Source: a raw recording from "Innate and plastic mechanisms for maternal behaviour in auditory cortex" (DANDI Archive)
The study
Mouse pups away from the nest emit ultrasonic distress calls, and virgin females can learn to retrieve them while co-housed with a mother and litter. The authors image calcium in excitatory or inhibitory neurons of female auditory cortex during pure tones, pup calls and calls morphed in tempo, and ask how much call sensitivity is innate and how experience and oxytocin shape it.

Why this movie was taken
It is one of many recordings made to compare call responses between animals with different pup experience. It shows the right auditory cortex, in vivo, of a co-housed virgin female (C57BL/6). Two-photon imaging of a calcium indicator (not named) in excitatory neurons; a cell brightens as calcium rises with firing. Calls with changed intervals between syllables were played, but sound times are not stored, so no brightening can be tied to a sound. One grey panel, scale not recorded. Excerpt of raw frames 412-645 of 1220, about 0.26 s apart, 0 to 59.14 s; running mean of 3 frames (0.8 s), so brief events are blurred; 0.9 px smoothing; fixed contrast; no motion or bleaching correction. It was not chosen for its content and may be uneventful.

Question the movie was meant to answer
Which excitatory neurons, if any, change in brightness while morphed pup calls are played, when, and for how long?

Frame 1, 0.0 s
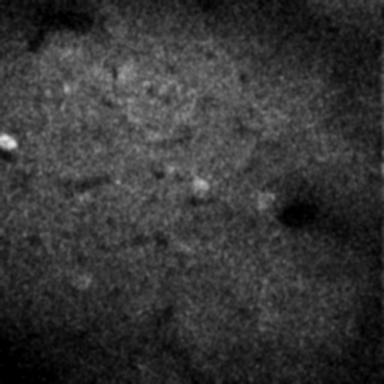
Excitatory (mostly pyramidal) neurons of the right auditory cortex are embedded here in neuropil, the mesh of dendrites and axons that carries their inputs. Sound-driven input, relayed through thalamus and neighbouring cortex, depolarises them. When they spike, voltage-gated calcium channels open and the indicator in the soma brightens, then fades over roughly a second or so as calcium is pumped out and unbinds. In other work, auditory cortex excitatory cells fire sparsely, held in check by local inhibition, so few should be active at once. The experiment asks whether cells in this co-housed virgin respond to pup calls whose syllable intervals have been altered, a test of how tightly they are tuned to call tempo.

At this moment the population looks largely quiet: most somata barely rise above the diffuse neuropil glow, and some appear only as faint rings or dark gaps. One compact cell at the field margin is very bright, a second near the centre is moderately so, and a dimmer one lies beside a large dark gap, probably a blood vessel, which contains no indicator. One frame cannot separate recent firing from high resting calcium or heavy indicator expression; only a rise and decay would show activity.

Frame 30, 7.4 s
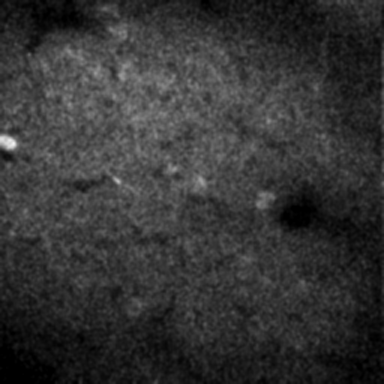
Activity stays sparse, with a few cells changing separately and no shared rise across the population. The moderately bright central neuron holds its signal for about 2 s, dims by about half by 5.3 s and stays low, while a fainter soma below and to its left, visible at the start, sinks into the neuropil within about a second. Both fit calcium being cleared after earlier firing, though the central cell's decline is slow for a single short burst. A soma near the upper dark gap rises briefly at about 1 s, fades by 3 s, and rises again more weakly at 7.4 s, as two small bouts of firing would do.

From about 7 s a thin process beside a dark, probably vascular, gap lights up along a short length with a faint tail, where only a dot was visible at the start. This is probably a dendrite or axon loaded with calcium, and no soma can be linked to it. Because small vessels fade in and out, slight focus shifts could explain some of these changes.

The marginal cell stays bright throughout, favouring high resting signal or expression over a brief response.

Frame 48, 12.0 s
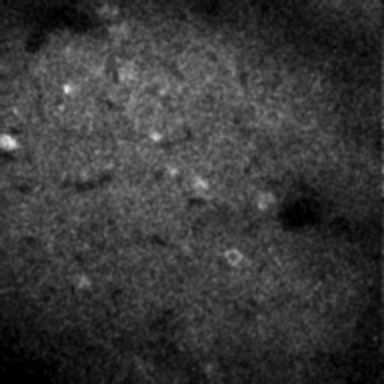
The population shifts from near quiet to several excitatory neurons brightening at different times, still a small minority of the visible cells. A small upper-left soma or process appears by 9.0 s, fades through 11.3 s and brightens again at 12.0 s, suggesting two bouts of firing. A lower-left soma emerges by about 9.7 s and persists. A compact body above the central neuron peaks near 11.3 s and is already dimmer at 12.0 s, as expected when calcium is cleared. The central neuron also recovers modestly.

At 12.0 s a soma below and to the right of the central neuron lights up as a ring, having been inconspicuous 0.8 s earlier. Its dark centre is probably a nucleus that excludes the indicator, so the rise lies in the cytoplasm. The process lit at 7.4 s is gone by 8.2 s, so its signal was brief.

Staggered onsets favour separate activation over one shared drive, though small focus shifts could contribute.

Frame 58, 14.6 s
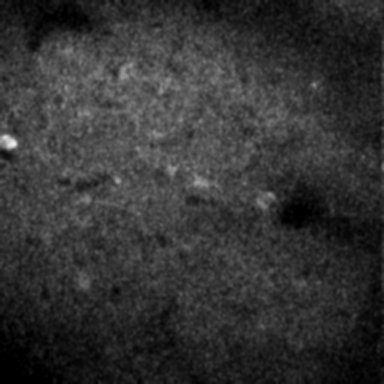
The burst of scattered activity is subsiding, and the cells fall back on different schedules. The ring-shaped neuron stays bright through 12.5 s, fades at 12.8 s and is nearly lost in the neuropil by 13.3 s, a rise and fall of under 2 s that fits a few closely spaced spikes followed by calcium clearance. The compact body above the central neuron fades gradually, almost disappearing by 14.6 s. The upper-left soma or process dims by 12.8 s, recovers at 13.3 to 13.6 s and is nearly gone by 14.3 s, so it probably fired once more on the way down.

The central neuron instead brightens further, is strongest around 12.8 to 13.8 s, then dims by 14.6 s, so it probably fired again while the others were recovering. Its triangular outline suits a pyramidal soma. A small spot beside the left vessel-like gap emerges at 14.1 to 14.6 s, where the short process lit at 7.4 s, so it is probably the same neurite active again.

By 14.6 s the central cell's outline and the dark gap below it have also changed shape, so a small focus shift may account for part of its late dimming.

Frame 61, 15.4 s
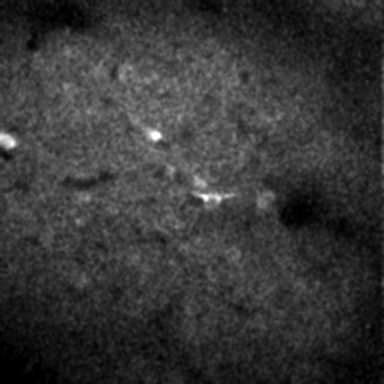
Several excitatory cells and neurites light up together, and the neuropil between them brightens by about 8% within a second, which points to a brief shared network event. A compact body above and left of the central neuron, probably the one that peaked near 11.3 s, rises from faint at 14.8 s to very bright at 15.4 s, with a thin tail suggesting a soma or thick dendrite with an attached process. Just below the central neuron, a thin process with two bright swellings emerges over the same frames, probably a dendrite or the edge of a soma filling with calcium. A small body below the left vessel-like gap, with a fine fibre leading away, also brightens near 15.1 s and is already fading. Frame averaging would turn even an abrupt step into this ramp.

The process appears where a dark gap lay, which suggests either a focus shift or a quiet, dim cell that has now filled with calcium. The second is more likely, because the large vessel-like gap and the soma beside it keep their shape and the tissue shifts sideways very little. The central cell's narrowing outline and the faint ring-shaped somata lower in the tissue, one of them the neuron lit at 12.0 s, still leave room for a small movement. Decay in place would favour firing.

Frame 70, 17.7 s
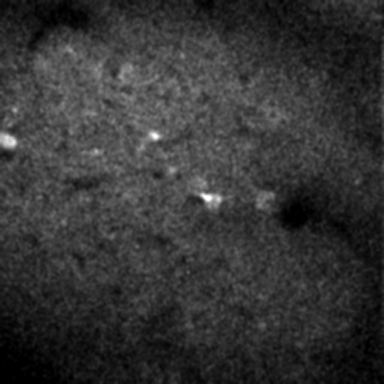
The structure below the central neuron now looks like a whole excitatory cell holding, then beginning to lose, a strong calcium rise. Its body fills in by 15.9 s beneath the bright process, making a triangle with side branches. The body peaks near 16.4 s and its upper edge stays near maximum to about 17.2 s; by 17.7 s both are falling. The right branch peaks with the body but has lost about three quarters of its signal by 17.7 s, when the body has lost less than half. The earlier "process with two swellings" was therefore probably the upper edge and proximal dendrites of this soma, and the thin branch's quicker fall fits faster calcium clearance where there is more membrane per volume.

The compact body above and left dims and shrinks through 17.4 s while keeping its position, then starts to recover by 17.7 s. Its decline in place strengthens the case for firing followed by calcium clearance, and the two cells' near-simultaneous onset leaves shared input possible.

Focus still contributes to detail: the compact body loses its upper-left tail by 16.4 s and shows a different one, down and left, by 17.4 s, as new small spots appear nearby. The branch's earlier brightening than the soma thus cannot be read as dendrite-first signalling.

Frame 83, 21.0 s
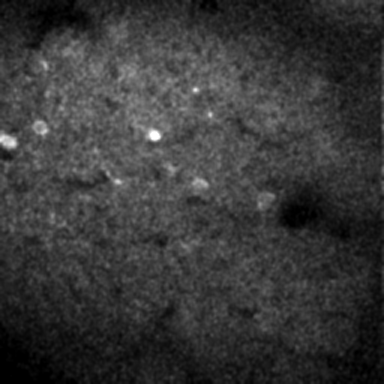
The two cells that had brightened together part ways, and then a second, wider group lights up almost at once. The triangular neuron below the central cell keeps fading and is lost by 20.0 s; after its right branch, its body and upper edge decline in step, as expected if firing stopped and calcium was cleared. The compact body instead rebounds by 18.2 s, dips modestly around 19.7 s and is bright again by 21.0 s. A single short burst should have faded, so it probably fired repeatedly, although its changing tail means focus still affects its signal.

By 21.0 s several structures stand out that were inconspicuous 0.5 s earlier: a ring-shaped soma beside the marginal cell, a small body above it, two puncta up and right of the compact body, and the short process beside the left vessel-like gap that was active before. The puncta are probably axonal swellings or cross-cut dendrites. The neuropil brightens by a few per cent over the same second and the central neuron starts to recover from its low level, while established cells keep their places. That combination favours near-synchronous activation, probably by shared input, over a focus shift.

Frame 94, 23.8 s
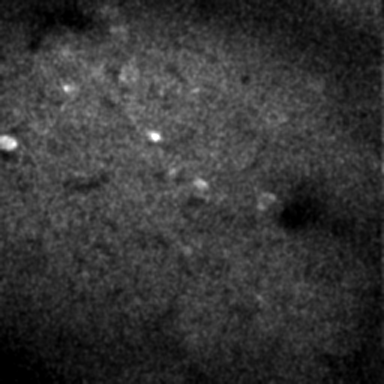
The group that lit up at 21.0 s reaches its height by about 21.5 s and then falls back over differing times, so this was a brief network bout with individual tails. The neuropil peaks with it, about 8% above its level at 20 s. The two puncta are nearly gone by 22.0 s, the process beside the left vessel-like gap peaks near 21.2 s and is lost by 22.8 s, and the ring-shaped soma holds until about 22.8 s, then fades into the neuropil by 23.8 s. Graded declines fit calcium clearance after firing, though the soma's ring also blurs into a patch, so the focal plane may have been leaving its nucleus too.

The central neuron joins late and strongly: it more than doubles from its low level at 20 s, shows a thin process up and left at 21.8 s, and peaks near 22.5 s, its strongest signal so far. This probably reflects its own burst within the bout. A soma beside the upper dark gap peaks near 21.8 s and is almost gone by 23.8 s. An upper-left spot appears at 21.5 s, dips at 22.5 s, then strengthens with a faint surrounding body, probably renewed firing or a soma edging into focus. The compact body stays bright throughout, favouring repeated firing or high resting calcium over one brief response.

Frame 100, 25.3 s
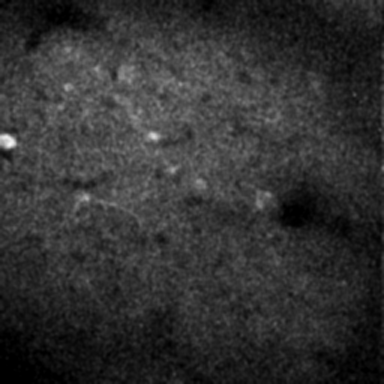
The bout has ended, and a long, thin neurite lights up as the established bright structures dim. Below the left vessel-like gap, the small body that brightened briefly near 15 s rises again from about 25.1 s and, by 25.3 s, a fine fibre arcs away from it, with a fainter strand running down the other side. This is probably a dendrite or axon filling with calcium, perhaps from spikes spreading along it. The body could be a soma's edge or a branch point, and nothing shows which way the signal travels.

Meanwhile the central neuron has been falling since about 22.8 s and reaches its low level by 25.3 s, the upper-left spot fades after 24.6 s, and the compact body falls mainly after 24.8 s. The compact body's fall argues against its high signal being purely a fixed resting level. The neuropil has also dropped by about 8% since 23 s, as expected when the network quietens. Calcium clearance could explain these declines, but a dark, vessel-like strip appears beside the compact body and its up-left tail becomes clearer, so a focus shift may contribute both to the dimming and to the fibre's appearance. The soma beside the large gap stays visible throughout.

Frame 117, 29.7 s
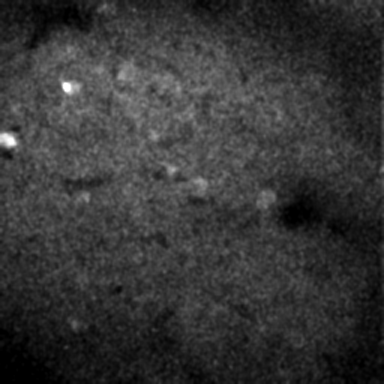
Calcium rises in several cells one after another, ending with a strong rise in the upper-left structure. The fibre's parent body reaches its highest level so far at about 27.1 s, when the compact body also recovers partly; both are low again by 28.4 s. Shared input could do this, but so could brain movement, and the fibre shortens along with them.

The marginal cell, bright and nearly steady until now, rises by about a third from 26.6 s, with a fuller centre, peaks near 28.5 s and is still raised at 29.7 s. It sits at the field edge, but the sideways shift is too small to bring in that much more of it, so firing on top of a high resting level is the likelier reading.

The upper-left spot, undetectable from 27.4 to 28.2 s, returns at 28.9 s on the edge of a faint ring-shaped body with a short process, and is intensely bright by 29.7 s. Its return to the same place favours renewed firing, probably in one pyramidal cell. The process disappears as the spot brightens, so focus may also be changing.

Lower in the tissue, the ring-shaped neuron that fired at 12.0 s lights again at 26.1 to 26.4 s and is almost lost by 26.9 s, and the lower-left soma seen earlier rises at 27.6 s and fades by 28.9 s.

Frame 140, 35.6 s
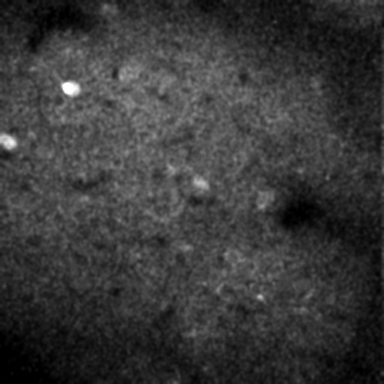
The upper-left neuron probably holds its calcium high through repeated firing, then loses and regains that signal. Its bright edge fills out into a compact body, strong from 30.7 to 32.8 s, then shrinks by 33.5 s and is down to a small spot at 34.6 s, before returning fully by 35.3 s, and a thin process shows at 35.6 s. Clearance followed by a new burst would fit. However, the central neuron dips within 0.3 s of it and also recovers, the fibre's parent body and fibre reappear in the gap, and the tissue shows its largest sideways shifts of the excerpt so far between 32 and 35 s. Tissue movement may therefore explain part of the dip, which weakens my reading of this neuron's earlier return as renewed firing.

The central neuron brightens by 30.7 s and is strongest at about 33.3 s before that dip, probably from another bout of activity. Two lower-left bodies, the known soma and a smaller one below it, brighten near 30 s and again near 33 s.

At 35.3 to 35.6 s, puncta and short neurites appear together in the lower-right neuropil, just as the upper-left neuron returns, and the neuropil brightens by about a tenth across the field within a second. A brief network event is the likelier cause, although the left vessel-like gap changes shape too.

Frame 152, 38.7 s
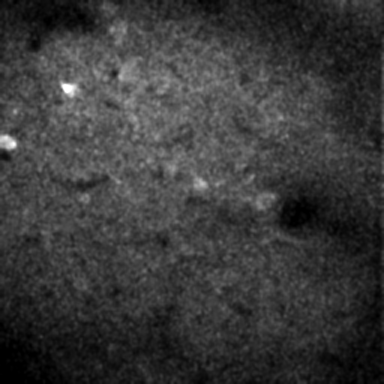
The upper-left neuron loses its high calcium signal over about 2 s, then regains it within half a second, as the rest of the population stays near quiet. It is full at 36.1 s, shrinks from 36.6 s to a small spot at 38.1 s, and is bright again, with a more angular outline, at 38.7 s. A slow fall and fast rise fits calcium clearance followed by new spikes. The fibre's parent body becomes clearer from 37.6 s and is still visible when this neuron recovers, which weakens my earlier idea that tissue movement simply exchanges the two. The new outline still leaves room for a focus change.

The lower-right puncta and neurites fade by 36.6 s, so whatever raised or revealed their signal was brief. The central neuron and the soma beside the large gap persist with little change.

At 38.7 s, a thin fibre below the large gap and a patchy soma near the upper margin appear together, from either activity or shifted focus.

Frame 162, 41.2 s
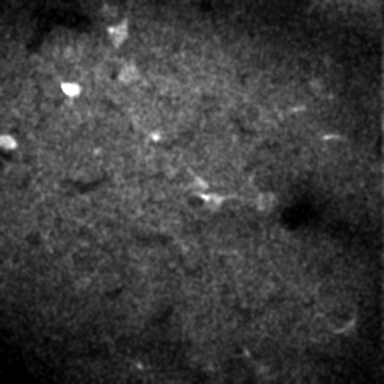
A succession of excitatory cells and neurites lights up over about 2 s, with staggered onsets riding on a field-wide neuropil rise that reaches about 11% above its usual level near 40.7 s. This looks like a network bout that recruits cells in turn. The patchy soma near the upper margin becomes a clear triangular, probably pyramidal cell with a process by 39.2 s and stays bright. A short neurite beside the left vessel-like gap rises with it, as it did at 21.0 s, but is nearly gone by 39.9 s, and one of the puncta seen at 21.0 s flickers at 39.7 s. The upper-left neuron fills out by 39.9 s and holds, consistent with continued firing.

The compact body returns abruptly at 39.9 s, and the triangular neuron below the central cell follows about half a second later, first as a thin process at 40.5 s and then as a partial body by 41.2 s. These two also brightened together around 15 s, so they may share an input. This time the soma beside the large gap changes its appearance too, most near 40.2 s, so a real focus shift accompanies the bout and could account for some of the new outlines. Neurites emerging beyond the large gap from 40.5 s carry the same ambiguity.

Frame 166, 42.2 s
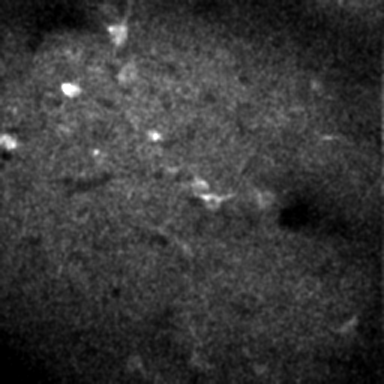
The network bout is at its widest, with about a dozen separate cells, spots and neurites bright at once, more than at any earlier moment. The upper-left neuron, the compact body and the triangular cell near the upper margin stay bright. Calcium has had about 2 s to clear since they lit up, so continued firing is more likely than one short burst.

The triangular neuron below the central cell is still gaining signal, with a bright upper edge, a longer right branch and a thin ring around a dim centre, probably its nucleus. Around 15 s its centre looked filled at its height, so either calcium is lower now or the plane cuts it at a different depth. The central neuron loses its slanting upper-left process and becomes rounder, which suits a small change of depth.

A spot left of the compact body, lit briefly near 17.5 s before, sharpens by 41.7 s and peaks around 42 s. Neurites beyond the large gap peak near 41.5 s and fade over the same second, while an oblique one appears below the central cells by 42.2 s. The neuropil is also falling from its peak, so the fading neurites fit calcium clearance as the shared drive wanes, although movement cannot be excluded.

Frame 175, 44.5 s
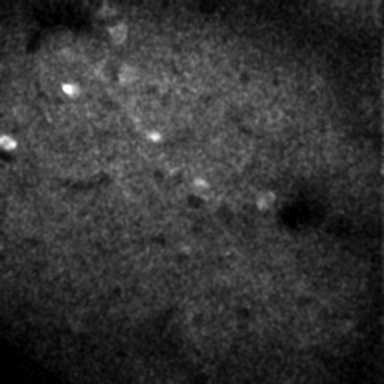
The bout that began near 39 s winds down, leaving the upper-left neuron as the main cell still holding high calcium. The triangular cell at the upper margin dims steadily over about 2 s to a faint soma without its process, consistent with calcium clearance after firing. The spot left of the compact body fades by 43.0 s, the lower-right neurite is nearly lost by 43.5 s, and the neuropil drops back to its usual level.

One cell fires late: a ring-shaped soma just below the upper-margin cell brightens with a short process at 43.0 to 43.3 s and fades within half a second, a brief calcium rise around an unlit nucleus.

The triangular neuron below the central cell peaks near 42.7 to 43.0 s and is almost gone by 44.5 s. Its right branch disappears first, by 43.5 s, while body and upper edge then fade together, the same order as at 17 to 20 s. In other neurons, thin dendrites usually clear calcium faster than the soma, so this order fits clearance after firing, and the dark gap beside it reopens as its light fades.

The compact body brightens again at 42.5 s, then dims modestly as its up-left tail returns, perhaps partly from movement. The soma beside the large gap persists.

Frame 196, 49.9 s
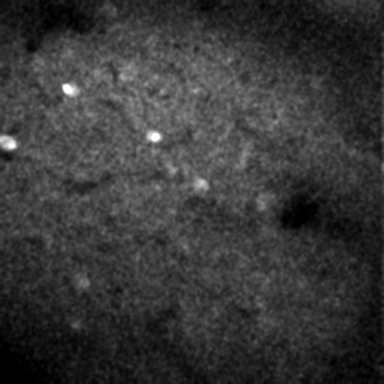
Activity passes between a few excitatory cells on separate schedules, without the crowd of small structures seen around 41 s. The compact body and the upper-margin cell both rebound at 45 to 45.6 s and fall by about 46.5 s, so the upper-margin cell had not finished firing when it faded earlier. The compact body then becomes intensely bright by 48.1 s and holds that signal to 49.9 s, longer than one brief burst would be expected to last, so it probably fired repeatedly. The upper-left neuron brightens earlier, by 47.1 s, while the compact body is still low, which argues against one shared drive for the pair. The central neuron stays subdued until about 48.5 s, then recovers.

Two lower-left bodies, the known soma and the smaller one below it, rise together from 47.1 s as they did near 30 s, are clearest around 48 s and have dimmed only partly by 49.9 s. Their repeated pairing suggests shared input, or two parts of one neuron. The punctum up and right of the compact body that lit at 21.0 s flares again from about 48.5 to 49.4 s, probably an axonal swelling or cross-cut dendrite of a cell that fires now and then.

By 49.9 s the soma beside the large gap blurs and the marginal cell changes outline, suggesting another focus shift.

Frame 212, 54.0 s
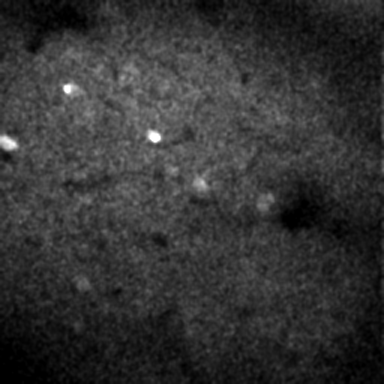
Another brief network bout recruits a new set of excitatory cells, led by a pyramidal-looking neuron above the compact body that gives one of the clearest calcium rises so far. Undetectable at 51.2 s, it stands out by 52.0 s as a ring around a dim centre, probably its nucleus, with a tapering process, likely a dendrite. The process is almost gone by 52.7 s, while the soma remains as a faint ring at 53.3 s and is lost by 54.0 s. Fast onset, slower decay and earlier loss from the thin process fit a short burst of spikes followed by calcium clearance. The compact body and central neuron keep their places, so movement explains this less well.

A branched neurite nearer the upper margin and a punctum are already bright at 51.2 s, before this soma, and fade by about 53 s, so they probably belong to other cells. The two lower-left bodies also brighten again, the larger peaking near 52.2 s and the smaller about half a second later. These near-coincident rises favour a shared input, with each cell following its own time course.

The upper-left neuron dips briefly near 51.5 s and recovers by 52.2 s, and the compact body stays high. The soma beside the large gap sharpens into a ring from 50.7 s, probably through refocusing.

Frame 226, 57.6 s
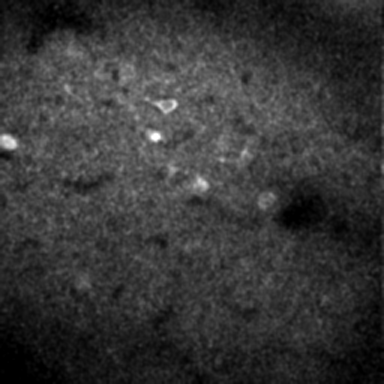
Two excitatory cells lose their calcium together, then a new bout of activity begins without one of them. The upper-left neuron shrinks by 54.5 s and is barely visible by 55.8 s, while the compact body dims more slowly until about 56.3 s. These graded declines in place fit clearance after firing stops. The central neuron is nearly steady and the marginal cell dips only by about a fifth near 54.8 s before recovering, so a general dimming cannot explain losses this large and lasting.

The compact body is bright again by 57.1 s, a rapid recovery that suggests renewed spiking. The pyramidal-looking cell above it, probably the one that flared at 52.0 s, returns as a faint ring at 57.1 s and is a sharp triangle with a tapering process by 57.6 s, probably a second burst. A punctum and neurite beyond the central neuron, faint at 56.3 s, peak near 57.1 s and are already fading.

This near-coincidence, with a rise of a few per cent in the neuropil, may reflect shared input, but the upper-left neuron stays low. The soma beside the large gap sharpens into a ring, so refocusing may add to the new cell's crisp outline.

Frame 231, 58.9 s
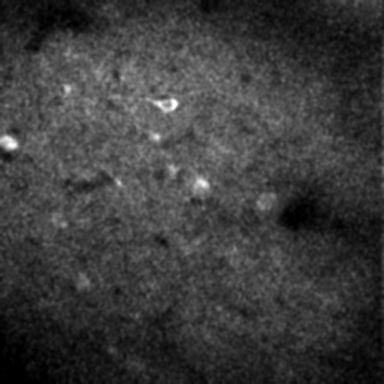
The pyramidal-looking neuron above the compact body gives the strongest calcium rise of this bout, probably from continued or repeated spiking. Its signal climbs for over a second to a peak near 58.4 s, higher than at 52 s, as its ring thickens around a still-dim nucleus, and at the peak a long, fine process, a dendrite or axon, stands out from its tapering end. By 58.9 s the soma has lost about a fifth of that signal and most of the process has gone, as expected if the thin branch, with more membrane per volume, clears calcium faster. The soma beside the large gap blurs while this cell is still brightening, so refocusing explains less of its rise than I suggested, although the fibre's brief appearance could still be a focus effect.

The compact body dims quickly by 58.1 s and stays low, while the central neuron rises from 57.4 s and holds a raised signal, so neighbouring cells take different courses within the bout. The punctum and neurite beyond the central neuron also fade. The short process beside the left vessel-like gap, active in earlier bouts, appears from 58.4 s and the upper-left spot partly recovers, from activity or small movement.

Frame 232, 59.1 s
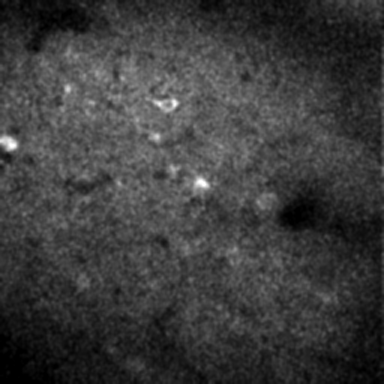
The pyramidal-looking neuron above the compact body goes on losing calcium, probably because its spiking has slowed or stopped. Its signal is now a little under 60% of its peak at 58.4 s, with the sharpest loss in this last 0.26 s step: its ring thins and dims around the nucleus while keeping its place and triangular outline, and the tip of its tapering process weakens. The central neuron meanwhile climbs to its highest level of the excerpt, and the neuropil has brightened across the field by about a tenth since 58.4 s. General dimming therefore cannot explain the first cell's loss, and a further wave of shared activity may be starting, with the central cell joining it. That cell's signal also becomes more compact, so focus could contribute.

The short process beside the left vessel-like gap fades, so its signal lasted about a second. The upper-left spot changes little and the compact body stays low, so neither joins the central cell's rise.

The excerpt ends before the pyramidal-looking cell's decay can be followed. Across the minute, a small, changing minority of excitatory cells brightened, often clustered into brief bouts, but without sound times none of this can be called a response to the morphed calls.

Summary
Excitatory neurons in auditory cortex fire when summed input overcomes local inhibition. Spikes let calcium in through voltage-gated channels, which brightens the soma, and the signal fades as calcium is cleared. Over 59 s, a small, changing minority of cells brightened, in line with sparse coding in awake rat auditory cortex (PMC2214813). Their activity was clustered: groups of somata and neurites lit near 15, 21, 35.5, 39 to 43, 52 and 57 to 59 s, usually with a 4 to 11% rise in the neuropil, whose signal sums many axons and dendrites (PMC5519560). Different cells joined different bouts and then decayed on their own schedules. The triangular neuron below the central cell fired strongly in two bouts, the pyramidal-looking neuron in two later ones. The compact and upper-left bodies held signal for many seconds, probably from repeated firing. The marginal cell was bright throughout but rose by about a third around 28.5 s. Sideways movement was mostly under a pixel, but focus changes near 34 and 40 s altered some outlines.

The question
The movie answers this partly: it shows which cells changed, when and roughly for how long, but not whether calls caused it. The pyramidal-looking neuron gives the clearest brief event (51.7 to about 53 s) and a second from 57.1 s that peaks at 58.4 s and is unfinished at 59.1 s. The ring-shaped neuron fired near 12.3 s for under 2 s and weakly near 26.4 s. The triangular neuron was bright from about 15.3 to 18 s and 40.5 to 44 s. The compact body was high from 15.4 to about 25 s, 39.9 to 46 s with dips, 47.6 to about 55 s, and briefly near 57 s. The upper-left neuron was high from 29.5 to about 54 s, with dips near 34.5, 38 and 51.5 s. The central neuron peaked near 22.5 s, 33.3 s and at the end. Two lower-left bodies rose together near 30, 48 and 52 s. Without sound times, none of these is a demonstrated call response.

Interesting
1. Activity came in bouts. About twelve separate structures were lit together near 42 s, where independent timing of the same events would rarely give more than eight, and the neuropil rose and fell with the count. The bouts could follow the calls, or be internally generated network events like those described in auditory cortex (PMC4168681). Confidence is high for the clustering, low for the cause. Sound times, and the same field imaged in silence, would separate these.

2. Ring-shaped somata tended to brighten briefly, whereas the filled upper-left and compact bodies held signal for many seconds. The filled cells could be bursting repeatedly, or could have indicator in the nucleus, which in other cortex goes with slower, wider calcium events (PMC9699699). The compact, central and marginal bodies also stand out in a tone recording of the same field, which suits a lasting difference in indicator or resting calcium. Confidence is low, since a plane missing the nucleus also looks filled. A z-stack with a nuclear marker and cell-attached recording would test it.

3. Thin processes faded before their somata in both events of the pyramidal-looking neuron and both events of the triangular neuron, as expected if thin branches clear calcium faster. Confidence is moderate for the order, low for the cause, because small focus shifts hit thin branches hardest. Fast volumetric imaging of a filled cell could test this.

